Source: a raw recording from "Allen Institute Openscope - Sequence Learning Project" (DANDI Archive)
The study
Awake head-fixed mice on a running wheel passively watch three 2 s greyscale natural movie clips (A, B, C) while two-photon imaging covers several visual cortical areas and depths. Training sessions repeat A-B-C for 50 min, then show random order for 20 min. The collection was made to ask whether cortical neurons come to predict a learned sequence, and whether this is common to several areas.

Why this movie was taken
One recording of many, not chosen for its content. Female mouse 703102 (141 days; Cux2-CreERT2;Camk2a-tTA;Ai93), 58 min into a session, in the random-order part after 500 A-B-C repeats; two earlier training sessions. Anteromedial visual cortex (AM), single plane 263 µm deep. GCaMP6f in upper-layer excitatory neurons brightens when a cell fires. Left: fluorescence. Right: dF/F against each pixel's clip median, 0% black to +113% white; activity lasting most of the clip would be hidden. Flickering speckle is noise. 142 frames, 0-59.32 s, about 0.42 s apart (4 raw frames averaged, so brief events blur); 1.17 µm pixels; motion-corrected. Stimuli change every 2 s (0.8, 2.8, 4.8 s...). Grey starts at 2.8, 32.8, 42.9, 46.9, 48.9, 52.9 and 58.9 s; clips otherwise. Recorded running speed is about 0 throughout.

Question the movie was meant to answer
Which cells brighten, when, and does this relate to the clips or grey screen?

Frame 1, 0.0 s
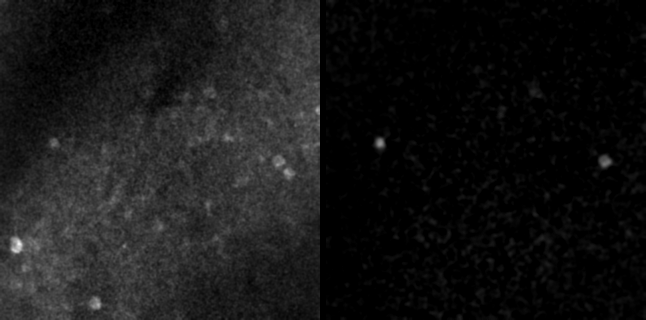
Excitatory pyramidal neurons in upper-layer AM, a higher visual area, sit here amid a dense neuropil of dendrites and axons. They receive feedforward input from primary visual cortex along with thalamic and other cortical input, while local inhibition generally keeps their firing sparse. Spikes open voltage-gated calcium channels, and the calcium that enters brightens GCaMP6f quickly. The signal then fades over hundreds of milliseconds, so it trails the firing that caused it. After 500 A-B-C repeats, the random order tests whether cells follow the images themselves or a learned expectation of what comes next.

At this moment a clip is on screen, the mouse is still, and the population is mostly quiet. Two widely separated somata stand clearly above their medians in dF/F, so both have probably fired recently; a third cell is faintly raised. One active soma has a close neighbour that is visible in fluorescence but silent in dF/F, which argues against a shared neuropil or motion signal. The brightest resting soma is also flat in dF/F, so its brightness reflects high indicator content, a filled cell or sustained activity rather than a new event. The dark band is probably the shadow of an overlying vessel. One frame cannot tell rise from decay, or link either cell to the clip.

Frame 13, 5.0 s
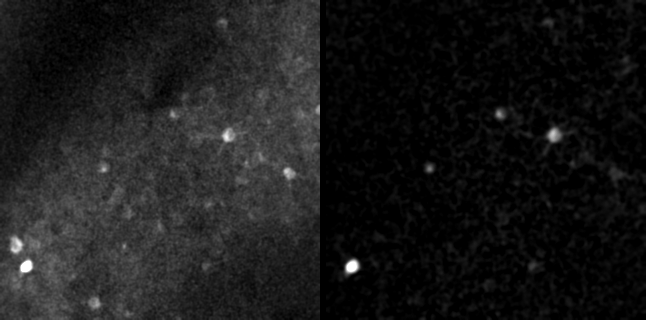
AM neurons are firing in small, changing groups, with the largest group so far forming around the grey-to-clip switch at 4.8 s, when clip A begins. Both somata active at the start have faded by 0.8 s, so their calcium was already being cleared. The silent member of the close pair then flares at 1.7 s while its partner stays quiet, so these neighbours fire independently. Its proximal dendrites light up too, probably because a burst back-propagated and opened dendritic calcium channels.

Grey does not silence the area: a few other cells are moderately raised at 3.4 s and fading or persisting at 4.2 s. The lower neighbour of the brightest resting soma, flat at 4.2 s, already saturates dF/F at 4.6 s, with two fainter cells, so it probably began firing in late grey or right at the switch. Only at 5.0 s does a right-central soma with visible dendrites join. The cell active at 1.7 s in the lower field is faintly raised again.

Feedforward drive reaches AM within about 100 ms, so image onset fits the soma that joins at 5.0 s. Spontaneous firing, or anticipation of the end of the fixed 2 s grey, fits the earlier cell better. One transition cannot settle this.

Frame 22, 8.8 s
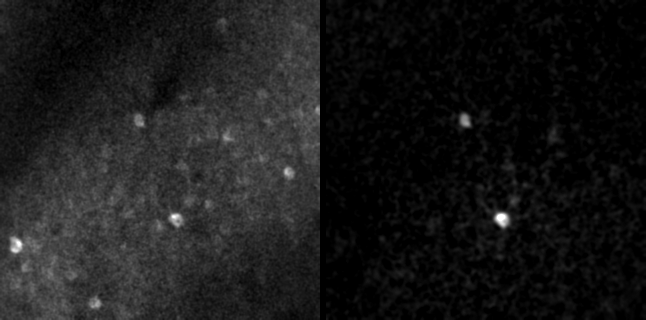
Three AM neurons respond to both showings of clip A that follow the grey, while other cells take turns around them. The soma with visible dendrites saturates dF/F by 5.5 s, is nearly back to baseline by 6.7 s, and saturates again at 7.2 s, about 0.4 s after the second showing begins, before declining. A close neighbour and a distant cell near the left edge of the field follow a similar course, both weaker the second time. Recovery between peaks, and the same early timing in both showings, suggest that images early in clip A drive these cells; shared network fluctuations remain possible after only two showings.

The lower neighbour of the brightest resting soma, intense at 5.0 s, is faint by 5.9 s and stays silent when clip A repeats, so the clip alone does not explain its brief burst. In the centre, one soma also peaks at 7.2 s, dims as its neighbour rises at 8.4 s, then flares at 8.8 s along with a cell beside the vessel shadow. That moment coincides with a third clip A beginning, so late-clip, onset and expectation-related firing cannot be separated.

The brightest resting soma rises modestly at 8.4 s, which weakens my earlier suggestion that it is merely filled.

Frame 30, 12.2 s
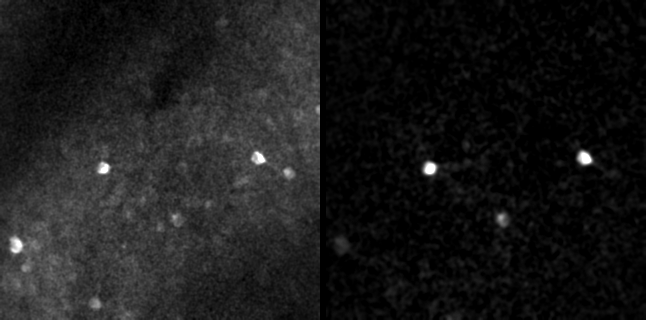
AM neurons continue to fire in a staggered relay, and clip A's third showing in a row again recruits the neuron with visible dendrites. It flares at 9.3 s, about 0.4 s into the clip that began at 8.8 s, and has lost over two-thirds of its signal by 10.1 s, as expected when a short burst ends and calcium is pumped out. Its close neighbour is only faintly raised, and the left-edge cell rises late, at 10.1 s. Three early responses in three showings make image drive the best explanation for the first neuron, while its companions vary. The central cell, strong at 8.8-9.7 s, declines until 10.9 s, then is raised again at 11.8-12.2 s, so it fires in two bouts.

Two neighbours on the far right peak at different times: the outer is raised by 10.1 s and fading from 10.9 s, just as the inner becomes intense with its dendrites visible. The inner cell dims a little by 11.8 s and strengthens again at 12.2 s, suggesting renewed firing. Its rise straddles the change to clip B at 10.8 s, so onset drive is possible but unproven.

Another soma jumps from faint to intense between 11.8 and 12.2 s, over a second into clip B; a feature within the movie, or spontaneous network input, fits better than onset.

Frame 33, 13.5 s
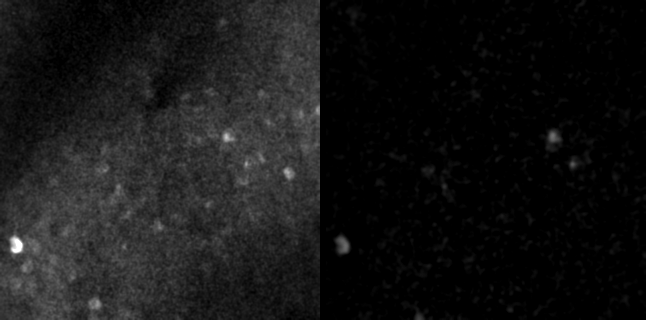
AM's strongest bouts end around the 12.8 s clip change, and only a modest new group replaces them, partly the neurons that clip A recruits. The cell that jumped late in the previous clip stays intense at 12.6 s, drops by 13.0 s and is nearly at baseline by 13.5 s, while the inner far-right cell and the central cell fade sooner. Such staggered decay suggests firing stopped at different times, with calcium then pumped out or buffered.

The brightest resting soma jumps at 12.6 s, with a process visible, then loses nearly half of that rise by 13.5 s. This bout supports it being a responsive neuron rather than merely filled, but it begins before the new clip.

The neuron that fired in three earlier showings of clip A rises faintly at 13.0 s, touching another profile, and strengthens by 13.5 s, when its close neighbour joins. This fourth showing again fits image drive, although the response is less than half as large. In mouse V1, episodes of firing to a natural movie likewise keep their timing while their gain varies across weeks (PMC8397750).

Thin neurites at 12.6 s fan out from a spot beside the vessel shadow that itself brightens by 13.0 s. They are probably the dendrites of one neuron, not a field-wide focus shift.

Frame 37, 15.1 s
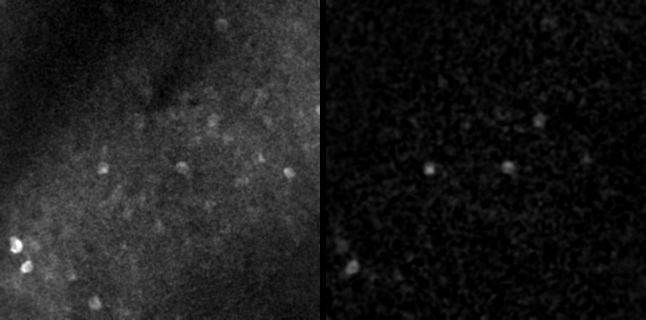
AM neurons thin out to brief, isolated bouts late in clip A, then a new group fires together around the change to clip C at 14.8 s. The pair raised after the previous change is fading by 13.9 s and almost gone by 14.3 s. The brightest resting soma dims, recovers partly at 14.3 s and is faint by 15.1 s, so its activity is ending unevenly. One lower soma flares only at 14.3 s, well into the clip, consistent with a short burst.

By 15.1 s, four separated somata are raised. One, absent at 14.7 s, is the lower neighbour of the brightest resting soma, intense at 4.6-5.0 s around the start of a clip A. It stayed silent through three later showings of clip A, so it does not answer every onset, nor every clip A; drive by images in clip C is plausible, and so is a shifting network state. The central soma is already faint at 14.7 s, though averaging may span the change. Background dF/F also rises across the field, but by about as much over the dark margins, where little tissue signal is seen, as over active cortex. Stray monitor light therefore explains it better than neuropil activity.

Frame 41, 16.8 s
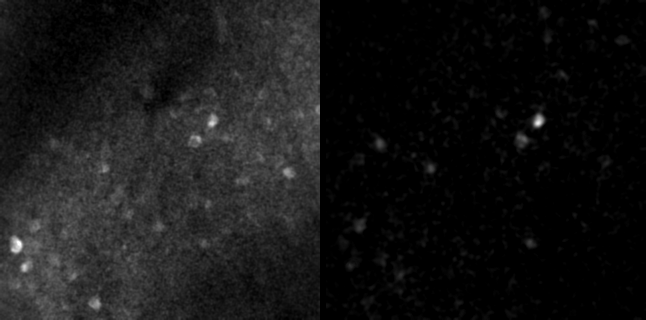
AM neurons that started firing around the 14.8 s clip change now divide into brief and sustained responders, while other cells join mid-clip. The central soma is gone by 15.6 s, so its bout, begun before the switch, ended quickly. The lower neighbour of the brightest resting soma peaks at 15.6 s and fades until nearly silent at 16.8 s. The left-central soma stays intense through 16.0 s, then declines. These later peaks suggest continued image drive or recurrent input rather than a pure onset burst, and refine my onset reading.

A cell by the vessel shadow appears at 15.6 s and is almost gone by 16.4 s, when two other separated somata become active. Such turnover fits cells tuned to different moments of clip C, though spontaneous firing could look the same.

The upper-right soma dips, then strengthens through 16.4 and 16.8 s as clip C ends, and its close neighbour lights up at 16.8 s. The first of the two was rising before the change, so late images in clip C fit it better than the onset of clip B; the neighbour's trigger is unclear. The field-wide background rise is mostly gone by 15.6 s, as stray light from a changing image would be.

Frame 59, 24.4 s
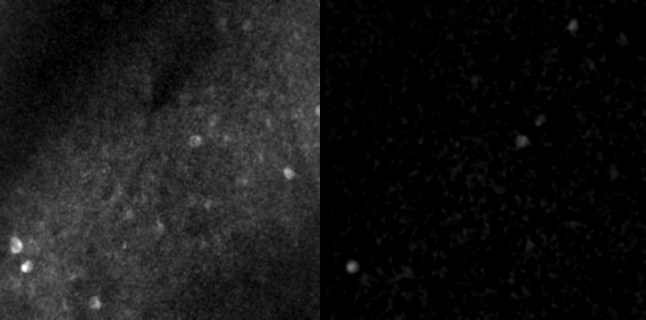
AM neurons fire in sparser but stronger bouts, with one to three cells dominating each moment, and clip A again recruits its neuron. A far-right soma is active at 18.1 s, well into clip B, and silent by 19.4 s. Clip A starts at 18.8 s, and the neuron that answered its four earlier showings is raised by 18.9 s and intense at 19.4 s, with its close neighbour weakly raised. It stayed quiet through the intervening clips B and C, so it is probably selective for images in clip A. Another far-right soma saturates dF/F from 19.8 s with branching dendrites; this mid-clip burst fits a later feature or spontaneous input. It dims from 21.5 s as firing wanes and calcium is cleared.

The close pair active at 16.8 s returns in the same order. One member is raised at 22.3 s and its partner is intense by 22.7 s, before or right as clip C ends at 22.8 s. Their last bout also fell at the end of a clip C, so late images in C, its offset, or expectation of the next clip could drive them.

The lower neighbour of the brightest resting soma peaks at 21.5 s, early in one clip C, returns to baseline at 22.3 s, and is intense again by 23.1 s, early in the next. Repeated early-C firing supports image drive, though it was also active during clip B. By 24.4 s all three cells are fading.

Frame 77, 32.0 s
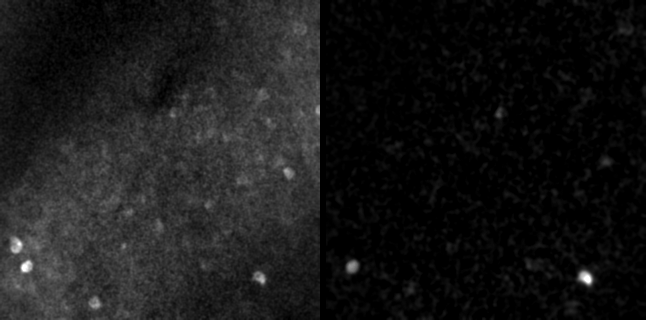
AM neurons fire one more group as clip B begins at 24.8 s, then fall into a quieter stretch before two strong responses by 32.0 s. Two of the cells fading at 24.4 s recover: one of the close pair peaks at 24.8 s, and the lower neighbour of the brightest resting soma at 25.2 s. A right-central soma rises with the switch, peaks at 25.2 s and has faded by 26.5 s, as a brief burst ends and its calcium is cleared. All are nearly silent by 26.9 s.

A cell beyond the vessel shadow flares at 27.8 s, and the same pair member rises briefly at 29.0 s, just after another clip C gives way to B. It has now fired at the end of four clip Cs in a row, whether B or another C followed. Late images in C, C's offset, or a learned expectation that A comes next could each explain this.

A lower-right soma and the lower neighbour of the brightest resting soma, still near baseline at 31.1 s, are raised by 31.6 s and peak at 32.0 s, when the lower-right soma saturates dF/F. A lag of roughly half a second or more into clip B fits early-clip features better than onset itself. Both were quiet in the clip B just before, so fluctuating network states must matter too.

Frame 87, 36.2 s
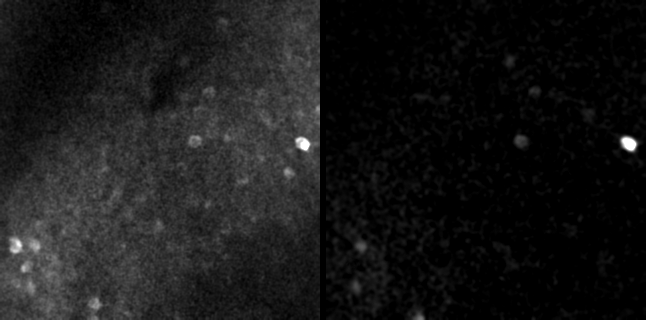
AM neurons quieten as the screen turns grey, then a new group starts firing late in grey and peaks around the return of clip C at 34.8 s. The lower-right soma is already fading at 32.8 s and nearly silent by 33.2 s, so its firing probably stopped before grey began. The lower neighbour of the brightest resting soma, a lower right-central soma and the inner far-right cell are all clearly raised at 34.5 s, before or at the very edge of the clip's return; the last two were already faint at 34.1 s. The outer far-right cell joins only at 34.9 s.

The lower neighbour was likewise intense before the earlier grey-to-clip switch completed. Twice now its bout has begun at the end of grey, which argues against pure onset drive. Anticipation of the end of the fixed 2 s grey, or spontaneous input, fits better; image drive could still prolong it. It is gone by 36.2 s, when the brightest soma's other neighbour, to its side, is faintly raised.

The outer far-right neuron saturates by 35.3 s with dendrites visible and remains so at 36.2 s, suggesting a stronger, sustained burst outlasting its neighbours. A vessel-side cell and a small lower-left group flare at 35.3 s and fade by 36.2 s, as a central soma faintly rises.

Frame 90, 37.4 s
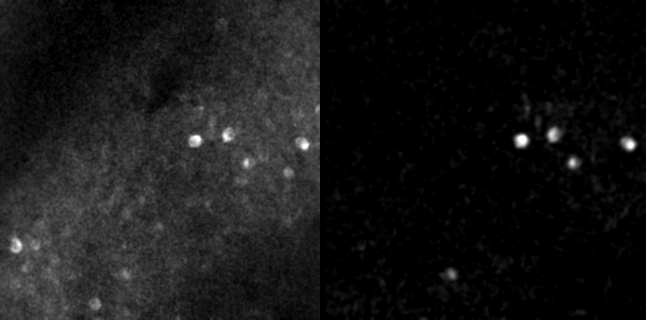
AM neurons hand activity over within a tight central neighbourhood as clip C gives way to clip A at 36.8 s. The central soma, one of the close pair that fired at the end of earlier clip Cs, is faint at 36.2 s, intense by 36.6 s and saturated at 37.0 s. Its activity again began before C ended. Its partner peaks at 36.6 s and is nearly gone by 37.4 s. For the first time here C is followed by A, the learned order, yet the pair behaves much as before, so these cells are not reporting what actually comes next.

The neuron that answered all five earlier showings of clip A appears at 37.0 s and strengthens by 37.4 s, when its close neighbour becomes intense too. Both were silent for over ten seconds beforehand, so images early in clip A are the likely drive, and the handover reflects late-C cells meeting early-A cells. Local recurrent excitation could still sharpen it. A distant lower soma also appears at 37.0 s.

The outer far-right neuron stays saturated through 37.0 s and dims only at 37.4 s, so its strong bout is waning. The side neighbour of the brightest resting soma peaks at 36.6 s and fades, while the lower neighbour stays silent: they are separate neurons firing at different times.

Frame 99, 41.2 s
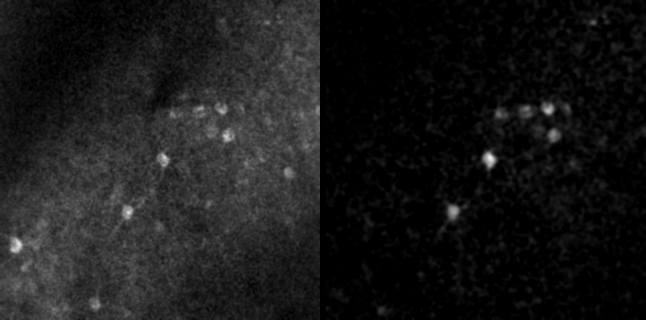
AM neurons finish one set of bouts, then clip A's next two showings each recruit the same neuron. The central cluster and outer far-right neuron dim by 37.9 s and are faint by 38.7 s, as calcium clearance outpaces any remaining firing. Meanwhile a lower-left group flares and fades, and two left-central cells are active at 38.7 s, late in the clip.

The clip-A neuron, raised at 37.4 s and gone by 38.7 s, is intense by 39.1 s, nearly empties by 40.4 s and rises again at 41.2 s. It has now answered all eight showings of clip A, usually within about half a second, whether grey, A, B or C came before, and has stayed quiet in every B, C and grey. This is strong evidence for selective drive by images in clip A rather than by sequence order.

At 41.2 s, cells near the vessel shadow and two left-central somata with thin, probably dendritic processes are active together. Background dF/F rises too, but only over active cortex; the dark margins do not brighten, unlike at 15.1 s. Shared activity of axons and dendrites therefore fits better than stray light. The field is stable, so slight movement does not explain the fainter, streaked profiles.

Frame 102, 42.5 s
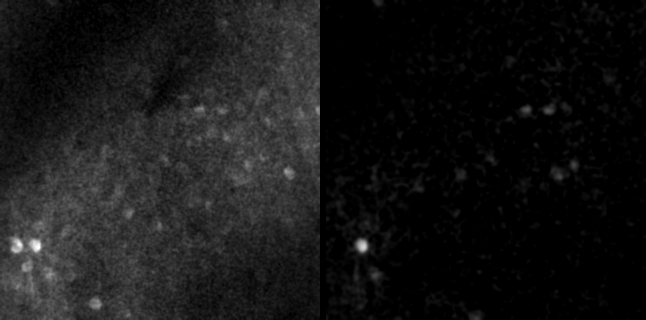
AM neurons recruited after the 40.9 s change drop out at different times, and a new strong bout begins late in clip A, before grey starts at 42.9 s. The two left-central somata stay intense through 41.7 s, then fall together by 42.1 s, as if shared drive ended and calcium was quickly cleared. The row near the vessel shadow fades more gradually and stays in place, as several active cells would. The clip-A neuron's close neighbour joins at 41.7 s, remains intense at 42.1 s and is nearly gone by 42.5 s. It peaks as the clip-A neuron itself fades, so the two probably respond to slightly different images in the same clip, or one relays activity to the other.

The side neighbour of the brightest resting soma is barely raised at 42.1 s but intense at 42.5 s, with probable dendrites visible below it. The brightest soma stays flat in dF/F, and so does the lower neighbour that fired around earlier clip starts, so three cells within about 30 µm are acting independently. This burst about 1.6 s into the clip is too late for onset drive; late-clip features, anticipation of the change or spontaneous input remain possible.

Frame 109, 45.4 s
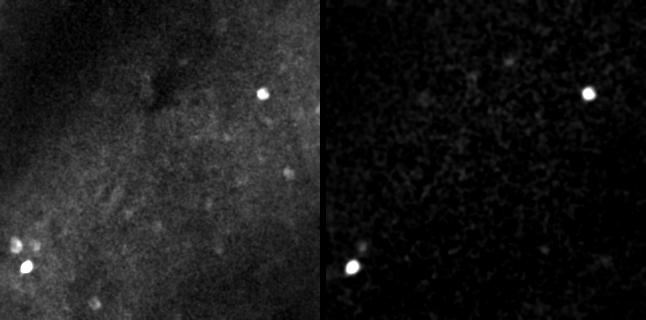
Two AM neurons fire strong, prolonged bouts during grey, so this area can be vigorously active without a clip. One is the lower neighbour of the brightest resting soma, flat at 42.5 s and saturated by 42.9 s, with thin processes beneath it. Its rise straddles grey onset, so an offset response, late-clip drive or spontaneous firing could have started it. An upper-right neuron begins later, faint at 43.3 s, strong by 43.8 s, then saturated with faint dendrites, which points to delayed network input, perhaps a response to unexpected grey. Both still saturate dF/F at 45.4 s, far beyond one GCaMP6f decay, so they probably keep firing.

Elsewhere a vessel-side cell peaks at 43.8 s and fades. The clip-A neuron's close neighbour fires again across grey onset, at 42.9-43.3 s, then drops out. The side neighbour of the brightest resting soma decays through grey, nearly doubles at 45.0 s as clip C returns, and halves again by 45.4 s. This small, brief rise fits image onset or rebound, but one sample cannot settle it. The lower neighbour, which had fired late in two earlier greys, is already saturated here, so no fresh response to the clip could be seen.

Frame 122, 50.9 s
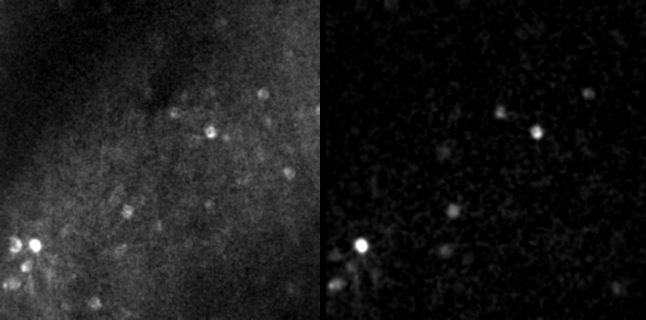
AM neurons stay active through about 4 s of grey (two successive grey periods), after a striking dendritic event within clip C. At 45.9 s a neuron beside the vessel shadow flares with several dendrites lit far from its soma, then fades over a second or so. Calcium this widespread probably means a burst that back-propagated or triggered dendritic calcium entry. The same fan of neurites appeared faintly at 12.6 s.

The close pair fires at 46.3-47.1 s, as clip C ends, in its usual order, this time with grey following. The upper-right neuron dims at 46.3 s, during the clip, and is saturated again from 47.1 s. In the second grey it rises once more at 49.6 s, about 0.7 s after onset. Three greys running with a bout make grey- or offset-related drive plausible, although spontaneous input remains possible. The lower neighbour of the brightest resting soma holds until 46.3 s, then wanes and is almost flat by 49.2 s.

At 50.1 s the side neighbour saturates with branching dendrites, and the lower neighbour and another cell join, while the brightest soma stays flat: selective shared input rather than neuropil spillover. This begins 0.8 s before clip A returns, so onset drive is not required; anticipation or recurrent activity could trigger it. Right-central and left-central somata are newly raised at 50.9 s, too close to the switch to assign.

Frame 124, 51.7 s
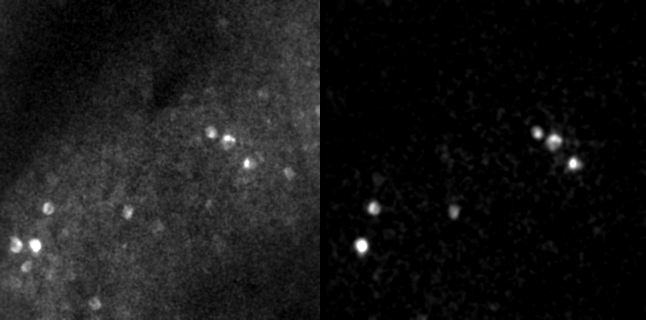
AM neurons shift from a grey-period group to a clip-A group within about 0.8 s of the clip's return at 50.9 s. The left-central soma, modest at 50.9 s, saturates by 51.3 s with several dendrites visible, then falls sharply by 51.7 s. This looks like a brief burst with probable dendritic calcium entry, timed as image-onset drive would be, and the same soma was also active early in clip A at 41.2-41.7 s. The right-central soma peaks at 51.3 s and dims, while two neighbours, faint at 51.3 s, become intense by 51.7 s. These two are the clip-A neuron and its close neighbour, so the first has answered all nine showings of clip A, here straight after 4 s of grey. Drive by clip A's images is therefore far likelier than chance firing, with relayed local excitation possibly helping. A left-side soma grows over the same two samples.

The vessel-side and upper-right cells fade, as do the two lower cells that joined the side neighbour of the brightest resting soma at 50.1 s. That neighbour itself stays saturated, so it probably keeps firing: shared input may have started the group, but did not end their bouts together.

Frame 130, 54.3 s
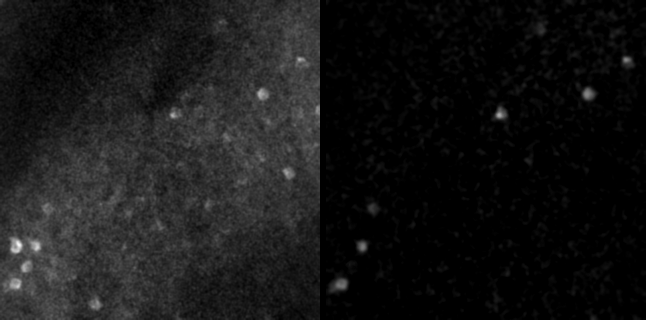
AM neurons exchange their clip-period group for a grey-period group around grey onset at 52.9 s. The right-central trio collapses within about 0.8 s, well before clip A ends, so their drive probably came from early-clip images rather than the whole clip. The clip-A neuron's close neighbour brightens again briefly at 53.0 s, as it did when clip A last gave way to grey, which hints at an added offset response. A vessel-side cell, silent at 52.6 s, is raised by 53.0 s and stays so through 54.3 s, longer than one brief burst would explain.

The upper-right neuron emerges faintly at 53.4 s and grows to 54.3 s. This is its fourth grey presentation in a row with a bout, again lagging onset by about half a second, which strengthens a grey-related or clip-offset response for it, although it climbs more slowly this time.

The left-side soma dims by 52.6 s, then flares again at 53.4 s, so it fires in both conditions. The side neighbour of the brightest resting soma wanes from 53.4 s, ending a bout of over 3 s. A lower-left soma with a touching profile rises at 54.3 s, 1.4 s into grey; it also joined the 50.1 s group late in the previous grey. Anticipation of the clip, or spontaneous input, is possible.

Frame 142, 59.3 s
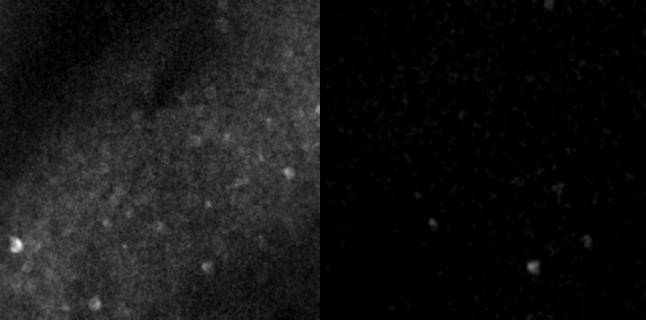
AM neurons end the grey with two strong late bouts, then a few clip-period responders take over and mostly fall silent around the last grey onset at 58.9 s. At 54.7 s, just before clip B returns, the upper-right neuron and the lower-left soma both saturate dF/F, so the grey group was still building when grey ended. The upper-right neuron is halved 0.2 s after the clip returns, joined by a neighbour just below it, and is nearly flat by 56.0 s. That decay supports a grey-related response, or one timed to the end of grey, although it has not reappeared by 59.3 s, when grey is only 0.4 s old.

A left-central soma, silent at 55.1 s, saturates by 56.0 s, so its bout began within the clip. It dims to 58.1 s, strengthens at 58.5 s and almost empties by 59.3 s; renewed firing in clip C fits image drive better than slow clearance. A right-central soma, active from 57.2 s, early in clip C, drops out with it.

The lower soma that fired at 1.7 and 34.9 s is raised early in grey. The end-of-C neuron stays quiet as this clip C ends. Across this minute one neuron tracks clip A faithfully and another marks most ends of clip C, while spontaneous firing and mid-clip bouts remain common. No cell's activity clearly shows sequence prediction.

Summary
Excitatory neurons in AM combine feedforward visual drive with recurrent input under inhibition. Spiking lets calcium in and brightens GCaMP6f, and the signal fades once firing stops. Over this minute the mouse stayed still and the population fired sparsely, in small groups that kept changing. Many bouts lasted about a second. Groups formed around several switches (4.8, 14.8, 24.8, 34.8, 40.9 and 50.9 s), but other cells fired mid-clip (19.8, 45.9 s) or late in a clip (12.2, 42.5 s), and some stretches were nearly silent (28-31 s).

One right-central neuron fired early in all nine showings of clip A. A neuron of a central pair fired as clip C ended. Grey did not silence the area. From 43 to 46 s two neurons saturated dF/F, an upper-right one and the lower neighbour of the brightest resting soma; both were still saturated at 45.4 s, after a clip had returned. At 50.1 s, still in grey, the brightest soma's side neighbour, a different cell, saturated and stayed high for about 3 s. By 51.3-51.7 s a clip-A group had joined it, and a grey-period group built up from 52.9 to 54.7 s. By 59.3 s most cells were quiet.

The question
Largely answered for a few cells. The right-central neuron peaked at 42% dF/F or more in 9 of 9 clip-A showings, and at most 14%, mostly leftover decay, in 20 presentations of B, C or grey. It fired whether grey, A, B or C came before, and stayed silent the six times C was followed by something other than A, so it follows the images rather than the learned order. Its close neighbour also favoured A, weakly at times. Nine of 62 active spots differed between stimuli beyond p = 0.01 (none to two when the stimulus order was shifted), and a later session from this mouse also held clip-selective cells. The best grey-timed evidence is the upper-right neuron, with bouts in the greys at 42.9, 46.9, 48.9 and 52.9 s; yet it outlasted grey at 45.4 s and was essentially silent after grey at 2.8 and 32.8 s. The lower neighbour of the brightest soma was already firing by about 4.6 and 34.5 s, as grey was ending, and also fired early in several clip Cs, so onset alone does not explain it. Most other cells fired too seldom to separate selectivity, anticipation and spontaneous firing.

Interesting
1. One central neuron fired at six of eight ends of clip C (16.8, 22.8, 24.8, 28.8, 36.8 and 46.9 s), often starting before the switch, whether A, B, C or grey followed, and hardly otherwise. It could follow late images in C, respond to C's offset, or carry a learned expectation of A. Confidence in the timing is high, in the cause low. Test: compare it before and after training, and cut clip C short or freeze its last images.

2. The upper-right neuron had a bout in four grey presentations in a row, usually about half a second after onset. It could signal clip offset, an omitted image or rebound from inhibition; in V1, sequence training raised activity when an expected stimulus was omitted (PMC10849505). Confidence is low to moderate, because earlier grey periods lacked it and slow state changes could mimic it. Test: average its activity over all grey and clip transitions in the session, then vary how predictable grey is.

3. Adjacent neurons fired independently: one member of a right-hand pair was active at 0.0 s and the other at 1.7 s, and the brightest resting soma and its two neighbours, within about 30 µm, each fired at different times. This suggests different tuning or inputs among neighbours. Confidence in the independence is high, in the cause low. The background rise at 15.1 s reached the dark margins equally and was probably stray monitor light, but the one at 41.2 s was confined to active cortex and may be shared neuropil input. Test: compare signal and noise correlations with distance, after correcting for both.

